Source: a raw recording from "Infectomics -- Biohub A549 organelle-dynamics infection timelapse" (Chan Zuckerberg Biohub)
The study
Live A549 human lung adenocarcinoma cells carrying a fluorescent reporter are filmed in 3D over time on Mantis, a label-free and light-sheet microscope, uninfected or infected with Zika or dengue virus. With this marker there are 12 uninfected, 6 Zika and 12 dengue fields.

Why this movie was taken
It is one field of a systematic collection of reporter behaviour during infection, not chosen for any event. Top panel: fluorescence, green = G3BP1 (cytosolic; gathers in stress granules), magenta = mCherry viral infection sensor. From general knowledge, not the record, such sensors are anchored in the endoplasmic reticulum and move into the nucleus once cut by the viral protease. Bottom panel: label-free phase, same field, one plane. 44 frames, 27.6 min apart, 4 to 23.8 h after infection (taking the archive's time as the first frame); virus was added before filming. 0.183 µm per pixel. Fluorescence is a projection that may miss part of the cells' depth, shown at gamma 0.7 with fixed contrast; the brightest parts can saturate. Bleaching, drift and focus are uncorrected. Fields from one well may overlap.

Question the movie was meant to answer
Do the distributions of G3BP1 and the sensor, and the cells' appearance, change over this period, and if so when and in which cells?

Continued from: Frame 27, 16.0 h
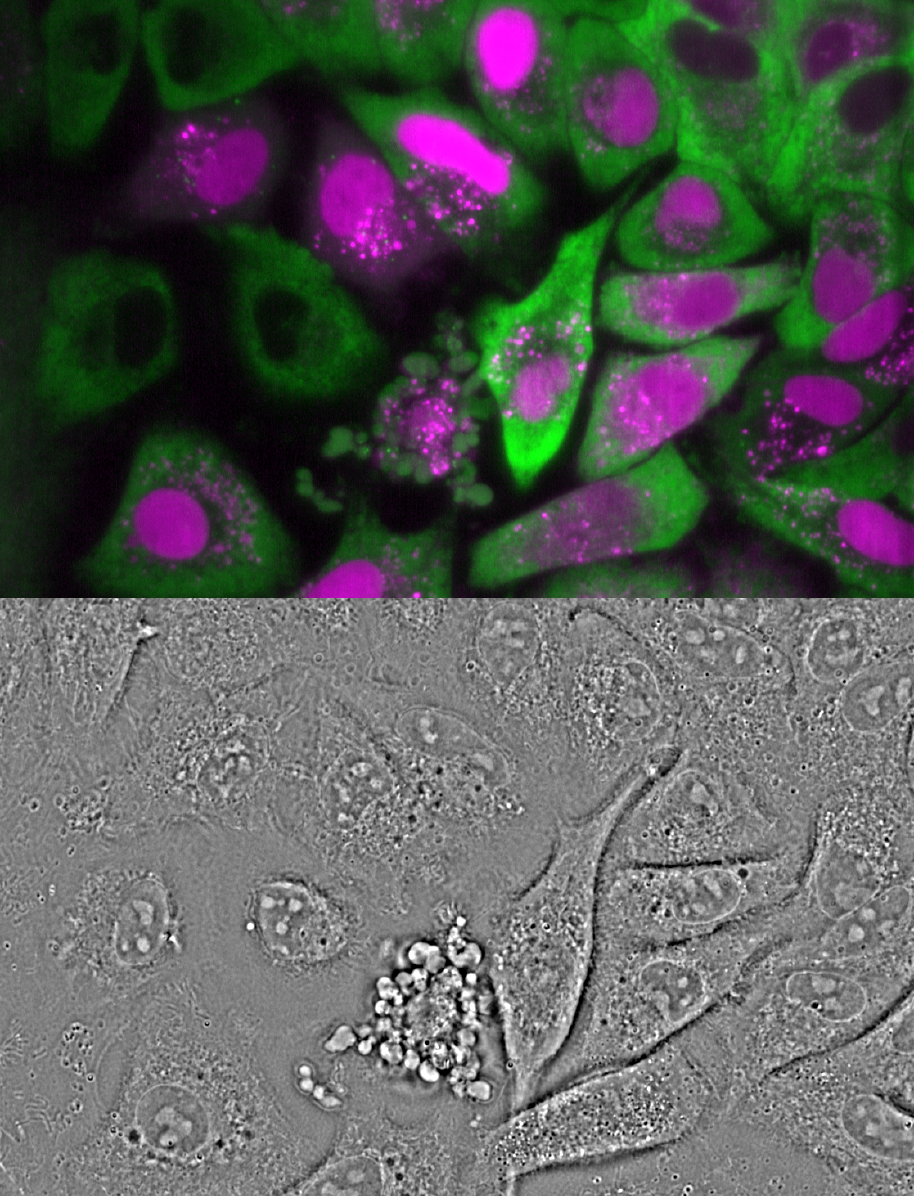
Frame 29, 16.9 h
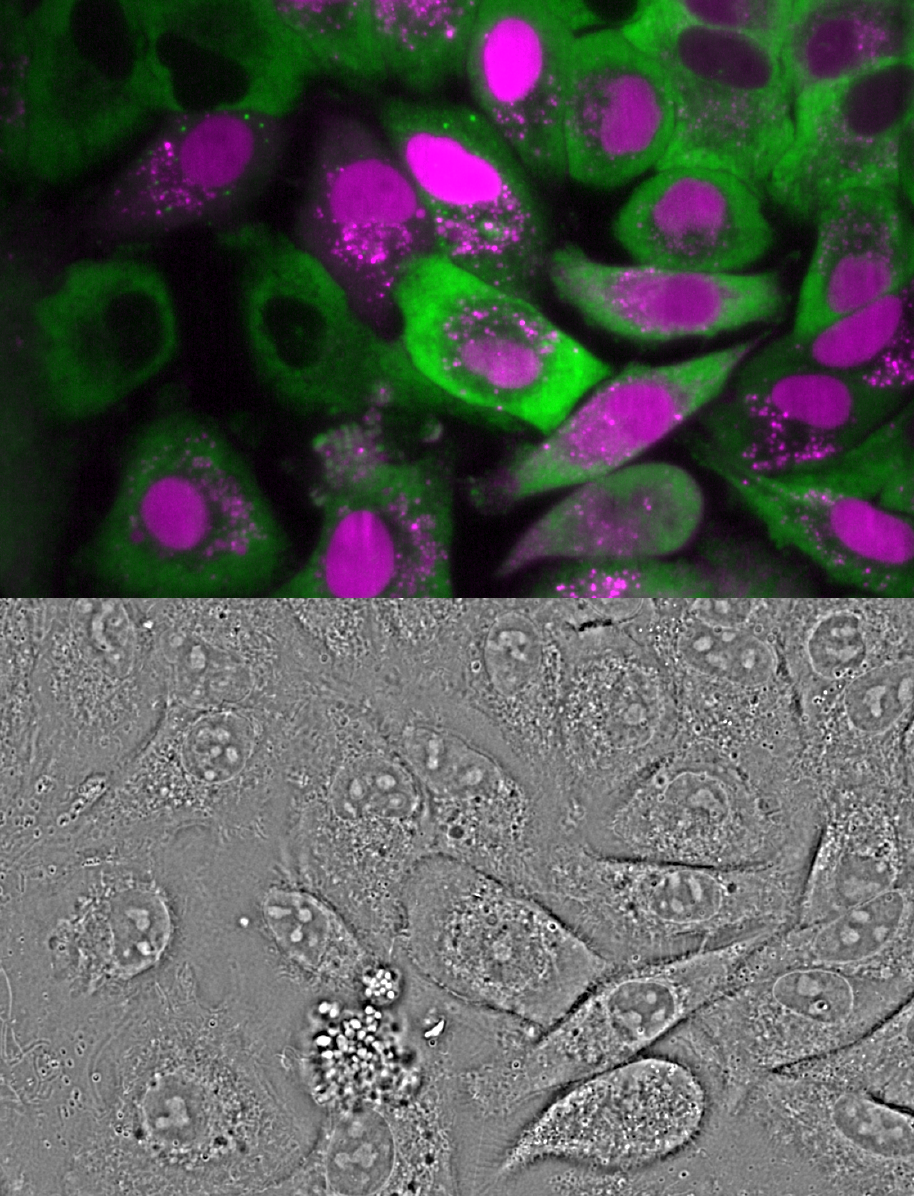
The dead binucleate cell breaks down further, and its neighbours take over its space. Its blebs become a tight cluster of smaller bodies by 16.9 h, lying against the cell below, and both G3BP1 and sensor fade within an hour. Membrane rupture after apoptosis would release soluble protein this way, though detached bodies may also have lifted out of the imaged depth. The G3BP1-rich neighbour is still healthy: it broadens and spreads, its sensor puncta ring the nucleus, and its nuclear sensor stays modest.

A few sharp G3BP1 specks sit beside the nuclei of the G3BP1-poor daughters, where scattered ones were already visible at 15.5–16.4 h, and at 16.9 h they also appear in one near-saturated daughter of the first candidate. These could be early stress granules, but they are few and tiny, while most G3BP1 stays diffuse.

The elongated cell at the crowd's lower edge contracts into a teardrop, its G3BP1 dims and its nuclear outline blurs. It may be retracting its rear, rounding for mitosis or becoming stressed. Other nuclear sensor levels change little.

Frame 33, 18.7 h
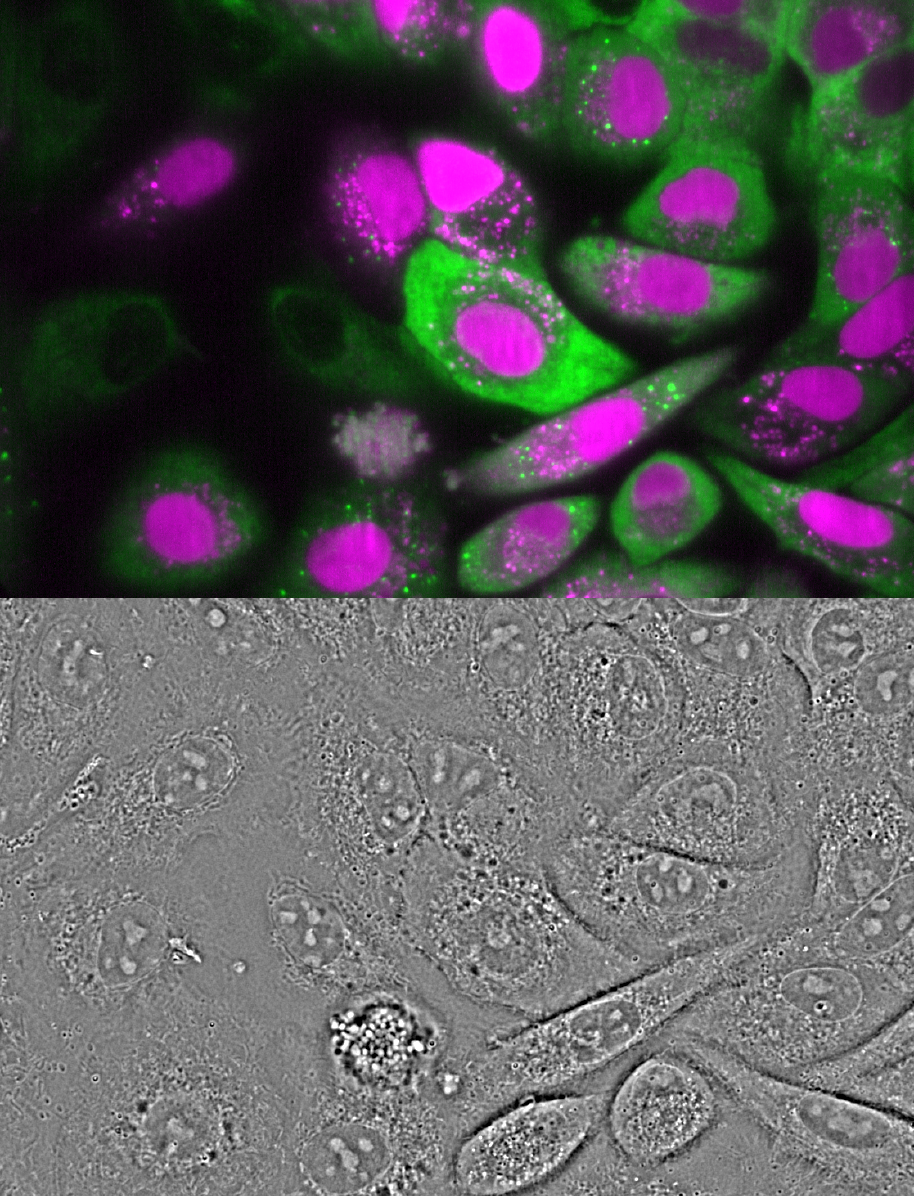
G3BP1 now condenses into distinct cytoplasmic granules in several cells, the first convincing stress-granule-like response. At 17.4 h fine specks appear in a rounded cell of the crowd, a daughter of the large cell, and across its flat neighbour, whose nucleus holds little sensor. The neighbour loses them within half an hour, while the rounded cell keeps fewer, clearer ones, so assembly and dissolution can be fast. The spindle-shaped cell, a daughter of the square cell, follows at 17.8 h; its granules enlarge by 18.7 h, probably by growth or fusion, as its nuclear sensor climbs toward saturation. Its sister shows none. Granules also appear in the cell below the corpse, in one at the crowd's far edge and in a G3BP1-poor daughter.

Two uninfected fields filmed the same way form no such granules, so imaging stress alone is unlikely. Stalled translation during dengue infection fits; a review describes delayed stress granules in dengue (PMC11962251). The first candidate's near-saturated daughters lack comparable granules, so the two signals aren't tightly linked.

The teardrop cell was entering division: it cleaves at 17.4 h and its daughters rebuild nuclei, one showing G3BP1 granules by 18.7 h. Dead-cell remains contract into a mass still holding both reporters, weakening the earlier rupture reading.

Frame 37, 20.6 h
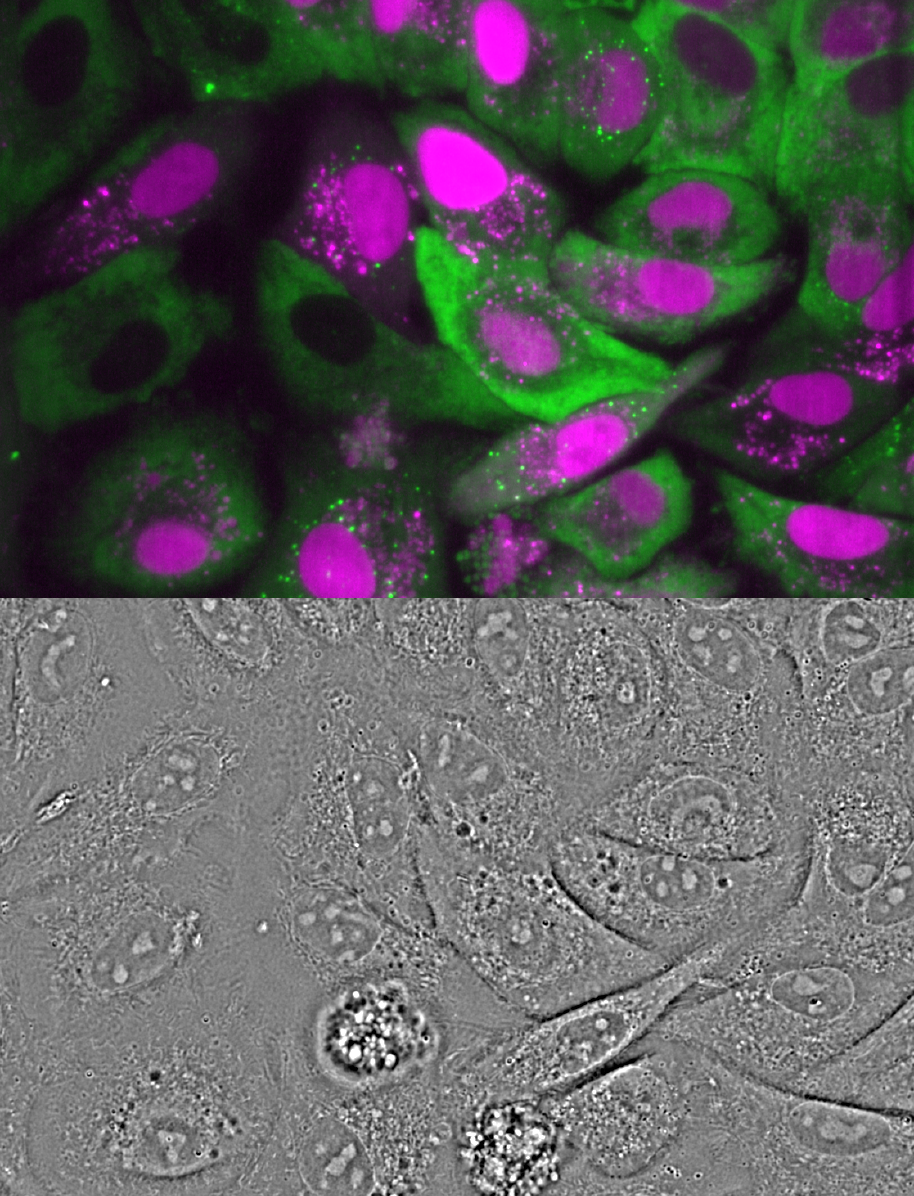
One of the teardrop cell's daughters, the one that formed G3BP1 granules, now dies. It is still a smooth oval with a nucleus at 19.2 h, but by 19.7 h it has collapsed into a core ringed by G3BP1-filled blebs, probably apoptosis again. By 20.6 h the core is a cluster of sensor puncta with little G3BP1, through leakage or a depth change. Its nuclear sensor was only moderate, so strong reporter release did not precede death; dengue, stress after division and imaging damage all remain possible. Its sister, without clear granules, survives and spreads by 20.6 h.

Granules alone don't predict death: the spindle cell and the rounded crowd cell keep theirs and stay intact. The cell below the first corpse also shows several, most clearly at 18.7 and 20.6 h.

At 20.6 h thin cells regain G3BP1 just as the G3BP1-rich cell's nuclear sensor falls, again suggesting a depth shift. The sensor-poor nuclei remain dark, so those cells' infection state is still unknown.

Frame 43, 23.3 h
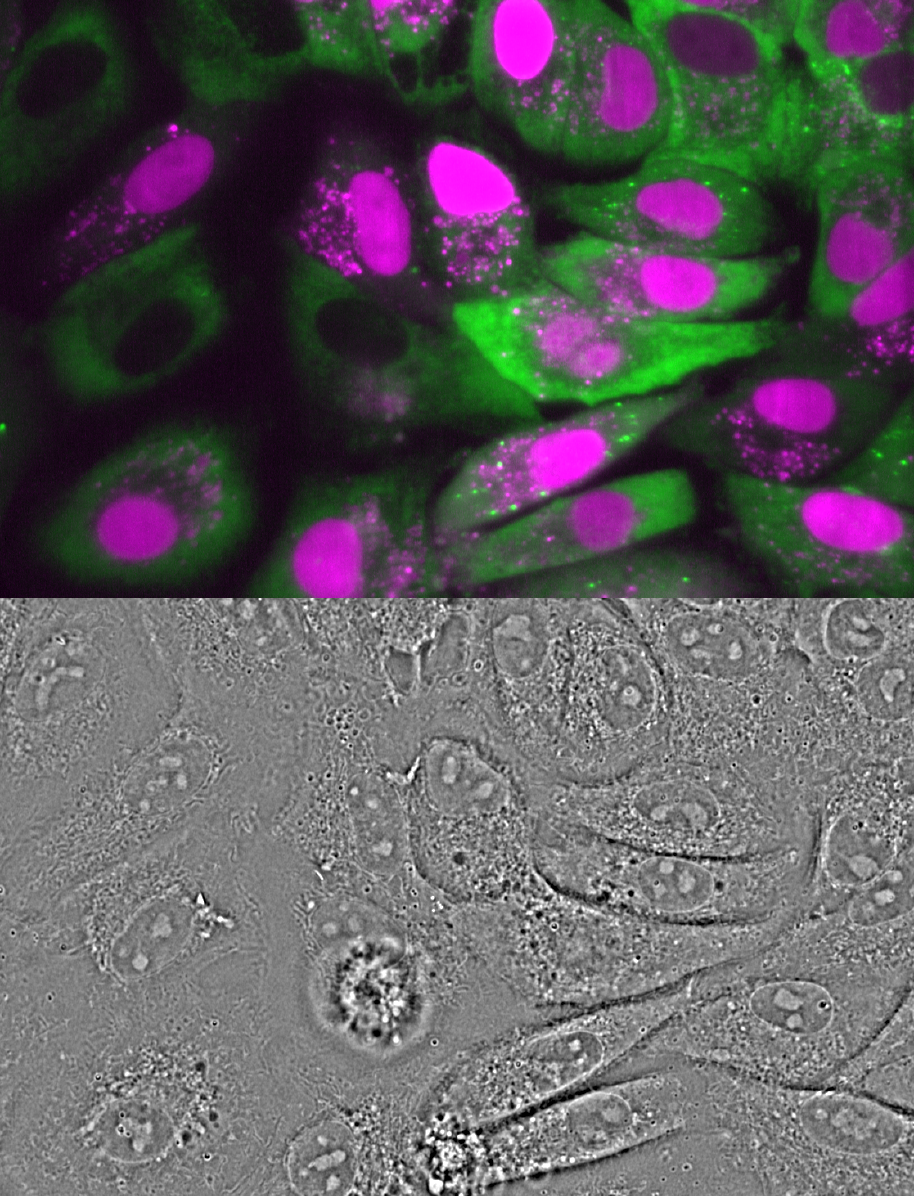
One crowd-edge cell with a bright sensor nucleus now fills with vacuoles. Clear spaces that exclude G3BP1 appear beside its nucleus at 21.0–21.5 h, enlarge, and by 23.3 h form a few large compartments divided by thin cytoplasmic strands, probably through fusion. Swollen ER or endosomes could produce this; nothing here identifies the membrane, and the cell has not collapsed.

The granule response shifts between cells. The flat G3BP1-rich crowd cell that briefly made granules at 17.4 h makes them again at 21.5–22.4 h although its nucleus stays low in sensor, and a neighbour joins at 22.4–22.9 h. The rounded crowd cell loses its own by 22.4 h, just as its sister, the upper of the two stacked cells, begins forming specks. Such repeated cycles recall the stalled and restarted translation described in hepatitis C infection (PMC11962251), though depth shifts contribute. The spindle cell keeps its granules beside a near-saturated nucleus, while the saturated daughter of the first candidate still lacks them.

The G3BP1-rich migrating cell's nuclear sensor turns abruptly from a smooth oval into two lobes at 23.3 h. Nuclear deformation or a different plane through an indented nucleus is possible; the cell remains spread. Both corpses lose fluorescence, and no new death is evident.

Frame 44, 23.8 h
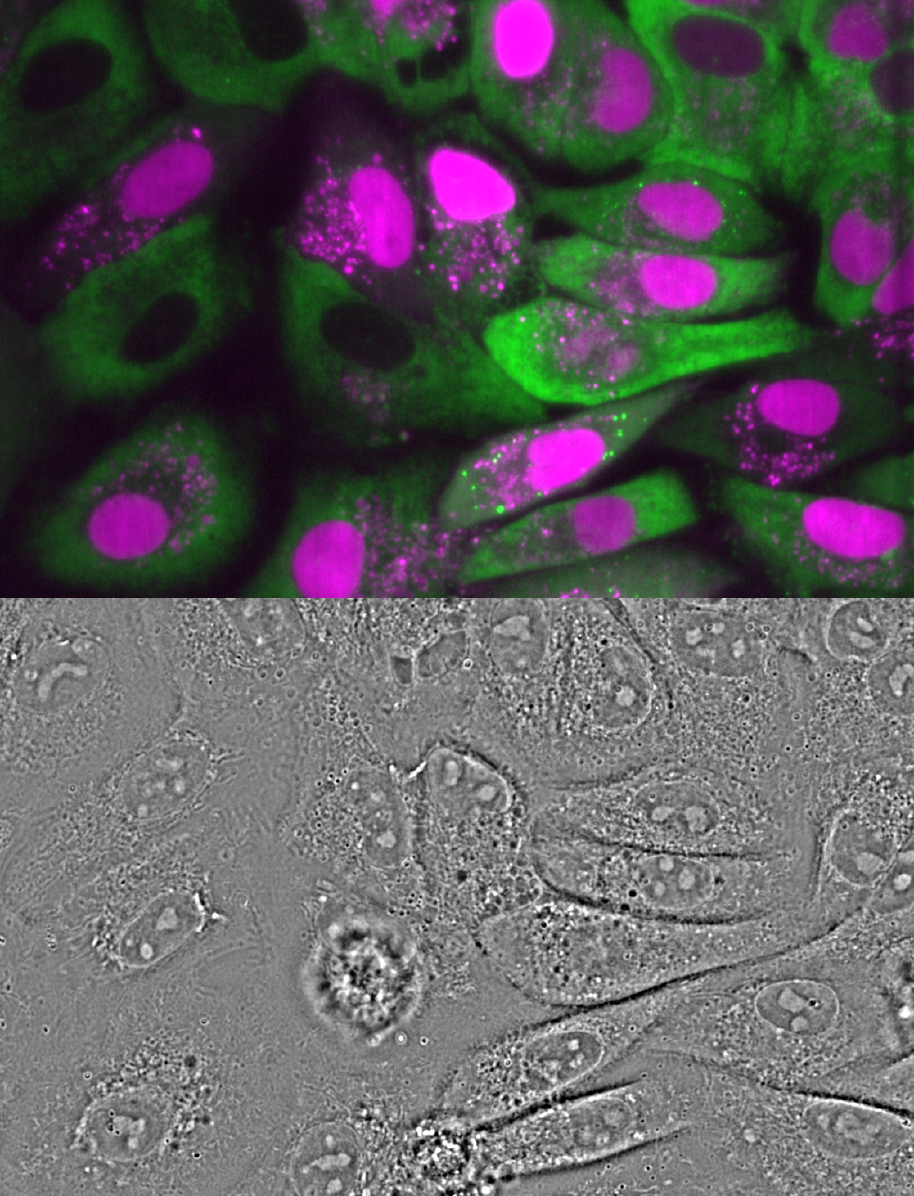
The G3BP1-rich cell is remodelling: its broad front rounds into a teardrop while the tail stays attached, and its nuclear sensor fades to two faint lobes as puncta scatter around them. Mitosis is not well supported. The dividing cells earlier spilled their nuclear sensor into the cytoplasm, whereas this cell's cytoplasm gains none. Phase shows no clear nuclear outline, but it showed none from 21.9 h either, while the sensor nucleus was still a smooth oval. Thin cells brighten in G3BP1 again, so a lower imaging plane cutting beneath an indented nucleus probably explains much of the fade; nuclear damage remains possible and the movie ends here.

The spindle cell keeps its granules beside a near-saturated nucleus, and the upper stacked cell keeps fine specks, so condensation persists in some cells. The vacuolated cell still holds its large compartments. Over the movie, nuclear sensor rose from about 5–7 h in the first cell and clear granules appeared from about 17 h, in only partly overlapping cells. Neither change developed in two uninfected fields and both did in another dengue field from this well, so infection is the likely cause, although no cell's infection is shown directly.

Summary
Two reporters follow the host's stress response and, presumably, dengue's protease in these A549 cells. Stalled translation should condense G3BP1 on mRNA into stress granules, while sensor cleavage should release mCherry into the nucleus. At 4.0 h G3BP1 is smooth and the sensor mostly perinuclear puncta, with moderate haze in several nuclei. One nucleus, already brightest at the start, begins to rise after about 5 h and nears saturation by 9.1 h; several others rise by 11.8 h. Mitoses cluster around 13.7–15.5 h: nuclear sensor spills into the cytoplasm and refills the daughters' nuclei, often within half an hour. A probably binucleate cell collapses into blebs at 16.0 h, and a second cell follows at 19.7 h, both probably by apoptosis. Clear G3BP1 granules appear from 17.4 h; they come and go in some cells and persist in the spindle cell to 23.8 h. One cell fills with large vacuoles from about 21 h. Most cells survive.

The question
Yes, distributions change. Nuclear sensor rises from 5–7 h in the first candidate and by 11.8 h in the binucleate, lower-left, large and G3BP1-poor cells; the spindle cell nears saturation by 18.7 h. G3BP1 granules form in several cells from 17.4 h: the rounded crowd cell, its flat neighbour, the spindle cell, one teardrop daughter, the cell below the first corpse and others. Appearance changes mainly through division, two deaths (16.0, 19.7 h) and one vacuolation. The near-saturated daughters lack persistent granules, while a flat cell with a sensor-low nucleus makes them twice, so the responses only partly overlap. Two uninfected fields, from one well, show no sustained nuclear climb and no comparable granules: G3BP1 spot counts reach about 50–135 per frame here after 17 h and about 5–20 there. Another dengue field from this well shows both changes, with granules already at 9.5 h. Infection is therefore the likely cause, and imaging alone is not. Which cells are infected is still inferred, and depth shifts blur small intensity changes.

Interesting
1. Nuclear sensor disperses at mitosis and rapidly refills daughter nuclei (13.7–15.5 h). It behaves as a soluble, importable pool, so daughters could inherit an old signal without new cleavage. In an uninfected field, daughters' nuclei stayed dim after division. I am fairly confident of the behaviour, less of its origin. Photoactivate the pool before division, block NS2B-NS3 afterwards, and compare a cleavage-resistant sensor.

2. The cell that was probably binucleate after failed cytokinesis (6.8 h) died by 16.0 h. Failed division may have sensitised it, but one death could be coincidence. Membrane and caspase reporters, with induced cytokinesis failure in infected and uninfected cells, would test this.

3. G3BP1 granules are cell-specific and can recur: the flat crowd cell makes them at 17.4 h, loses them within half an hour and makes them again at 21.5–22.4 h, while the rounded crowd cell loses its own by 22.4 h and the spindle cell keeps them. Translation may stall and restart, as described for hepatitis C (PMC11962251). Confidence is moderate, because depth shifts could hide granules. Full-depth imaging with a translation reporter, then staining for viral RNA and eIF4G, would distinguish these.

